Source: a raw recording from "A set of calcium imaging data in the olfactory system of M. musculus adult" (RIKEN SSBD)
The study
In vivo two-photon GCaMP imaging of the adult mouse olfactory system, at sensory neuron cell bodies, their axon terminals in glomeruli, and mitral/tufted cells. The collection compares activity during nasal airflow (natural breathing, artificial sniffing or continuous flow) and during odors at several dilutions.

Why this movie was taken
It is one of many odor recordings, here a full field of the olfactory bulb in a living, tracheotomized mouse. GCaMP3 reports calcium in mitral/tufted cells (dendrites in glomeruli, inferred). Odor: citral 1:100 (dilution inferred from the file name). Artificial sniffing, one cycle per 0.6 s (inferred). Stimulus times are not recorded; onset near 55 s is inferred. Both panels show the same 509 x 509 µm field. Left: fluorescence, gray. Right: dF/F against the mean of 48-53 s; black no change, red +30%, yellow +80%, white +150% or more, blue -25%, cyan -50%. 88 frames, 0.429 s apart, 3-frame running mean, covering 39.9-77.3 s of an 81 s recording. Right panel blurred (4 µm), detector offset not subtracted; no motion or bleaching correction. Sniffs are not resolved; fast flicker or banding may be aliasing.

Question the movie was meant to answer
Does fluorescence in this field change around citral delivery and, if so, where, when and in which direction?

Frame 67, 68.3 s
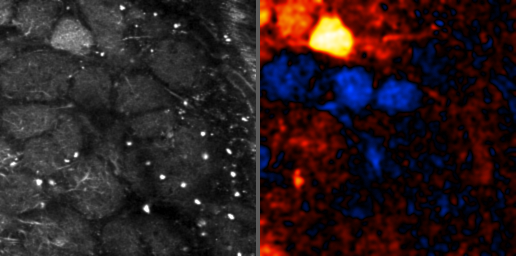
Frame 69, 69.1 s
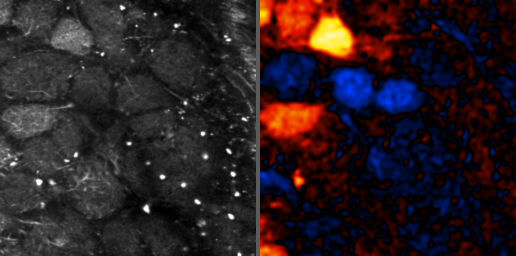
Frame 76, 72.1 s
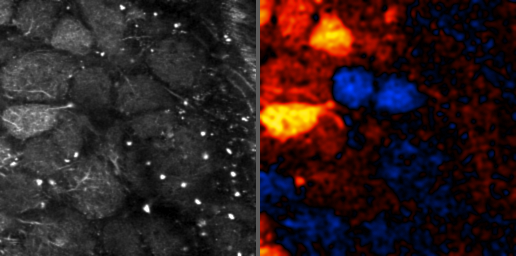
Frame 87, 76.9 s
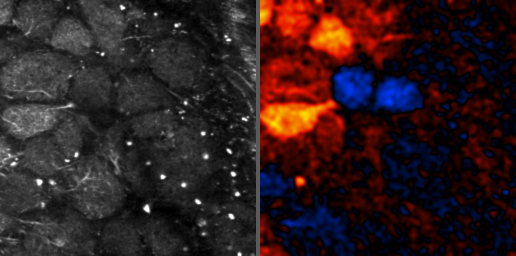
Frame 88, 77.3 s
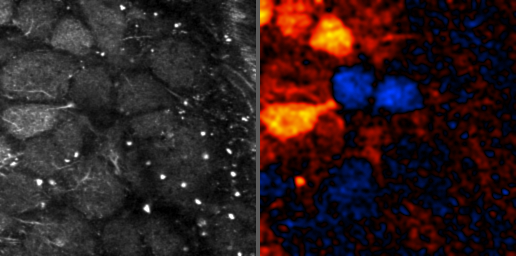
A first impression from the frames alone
Delayed post-odor rebound in a glomerulus whose citral excitation had already faded. Frames: this glomerulus peaks early, declines during the odor and is close to reference at 68.3 s. It then refills to its sharp borders at 68.7-69.1 s, reaches about +70% by 70.9-72.1 s and is still raised at 77.3 s. Inference: an on-transient, a gap and a slow off-response in one glomerulus suggest release from inhibition, rebound excitability or late axon firing. Simple GCaMP3 decay cannot make a second rise.

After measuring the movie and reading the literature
One glomerulus rises again after citral fades
In a mouse's olfactory bulb, one smell-processing unit brightened when citral apparently arrived, dropped when it apparently stopped, then brightened again about a second later for at least eight seconds, in three of three trials; on-and-off responses of this kind are already known, and the cause here is untested.

What cannot be tested comes first: there is no odor or airflow trace, blank trial, odor-duration series, axon-terminal imaging or pharmacology. Odor offset is inferred from the common decay at about 67-67.4 s, and the cause of the finding is untested.

What is seen is robust. The tapered glomerulus at the left edge peaks at +141%, settles near +45%, falls with other glomeruli to +10% at 68.3 s, then climbs to +58% at 69.1 s and about +93% at 71-73 s, and is still +76% at the end. The late rise is 64-69% in 3 of 3 citral trials, against a pre-odor maximum of 2.6%. Trough and first rise fall on the same frames in all three. The trials are separate recordings of the same field. The first reader was wrong that excitation had faded during the odor: it held a plateau until offset.

Movement is below half a pixel, background subtraction keeps the sequence, and averaging three frames of a monotone decay gives no second rise.

Across 21 hand-drawn regions, 4 rise late in all three trials and only the target exceeds 30%. Seven regions are strongly driven throughout the odor; none has the late rise in all trials. Four of these seven are near baseline at 71-73 s, which disfavors a second strong citral pulse. Three of the seven are still raised, and one drifts up slightly late in two trials; these count toward lingering odor. The triangular glomerulus rises during the offset itself, and the large one above undershoots and partly recovers.

My preferred account, at about 0.45, is an ON-plus-OFF response of mitral/tufted dendrites released from bulbar inhibition. Lingering citral on a sensitive receptor, or late sensory firing, stands at about 0.35: the tail of at least 8 s favors it, and the dip before the rise counts against it.

The record does not describe this, and the paper was not found, so whether Figure S4 plots it is unknown. The nearest opened paper, PMC8474650, reports both on and off responses in 28 of 500 mitral/tufted glomerular measurements, with such dynamics not seen in input. OFF cells whose latency tracks odor duration are known among juxtaglomerular neurons (PMC3578271). What remains new is small: the timing of a repeatable example in one glomerulus of one field. Varying odor duration while imaging its axon terminals would separate the two main explanations.

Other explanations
1. Sensory or peripheral origin: lingering, falling citral on a sensitive receptor, or sensory neurons firing late or escaping block or adaptation. For: onset overshoot; tail of at least 8 s; 3 of 7 strongly driven regions (plateau at least 0.5 in every trial) are still raised at 71-73 s (top-left +0.25-0.51, triangular +0.88-1.17, small top-right +0.36-0.53). Against: the target dips with the others before rising; falling concentration alone predicts an immediate rise, as in the triangular one. About 0.35.
2. Second odor or airflow pulse. For: fixed time, no stimulus trace; the small top-right region rises slightly above its pre-odor maximum in 2 of 3 trials. Against: 0 of 7 strongly driven regions show the late rise in all three trials, and 4 of 7 are within -0.10 to +0.17 of baseline at 71-73 s. This disfavors a second strong citral pulse; a weak pulse, or airflow alone, is not excluded. About 0.1.
3. Event at a fixed time unrelated to odor: no comparable event in 15 s of baseline, no blanks. About 0.05.
4. Motion, focus, bleaching, scatter, running mean or display: drift at most 0.4 px, sharp borders, survives background subtraction; a 3-frame mean of a monotone decay gives no re-rise. About 0.02.
5. Slow GCaMP3 decay alone: excluded by the fall and second rise.

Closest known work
PMC8474650, nearest (opened passages): two-photon mitral/tufted glomerular imaging in mice; 28/500 output measurements had both an on and an off response, 2/500 an off response only; complex dynamics not seen in input. Same: compartment, ON plus OFF, glomerulus-specific. Differs: repeated 3-s odors; no OFF latency or duration in the passages read.
PMC3578271 (opened passages): juxtaglomerular OFF cells whose latency tracks odor duration; rebound spiking in 4/7 inhibited cells. Differs: interneuron cell bodies.
PMC6397952 (opened passages): mitral/tufted cells selective for concentration decrements. Differs: sniff-scale spiking.
PMC8059884 (opened passages): diverse, repeatable glutamate input, including slow returns after offset; supports the peripheral rival. No second rise in the passages read.
PMC3610170 (opened passages): apparent offset responses from sniff bursts in awake mice; here sniffing is artificial (inferred).
PMC11908152 (opened passages): non-monotonic concentration responses; supports the falling-concentration rival.
PMC3761593 (odor afterimage): not in the open collection.
Left as new: only the measured gap of about 1 s and the tail of at least 8 s for citral in this glomerulus.

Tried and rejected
Drift, near-duplicate frames and saturation (0.1%) are not the cause. Temporal averaging cannot create the re-rise, but limits timing to about one or two frames. The gap ROI above the target copies it, as scatter or ROI overlap would.
Noise correlation from frames 70 and 74 (0.31-0.39) includes shared signal; on baseline frames it is about 0. Deconvolution with an assumed 0.6 s decay is illustrative only.
Measurements against my first draft: it said strongly driven neighbors stay near rest; this holds for 4 of 7, not all. The top glomerulus drifts up slightly late in two trials (+0.11 to +0.24 and +0.17 to +0.30). Trials are not identical everywhere: one glomerulus (B2) peaked at +2.01 in Citral_7 but +0.13 and +0.27 in the others.
Paper searches failed; PMC4219419 had no match for offset terms, and PMC4672005 gave only sniff-timing passages.

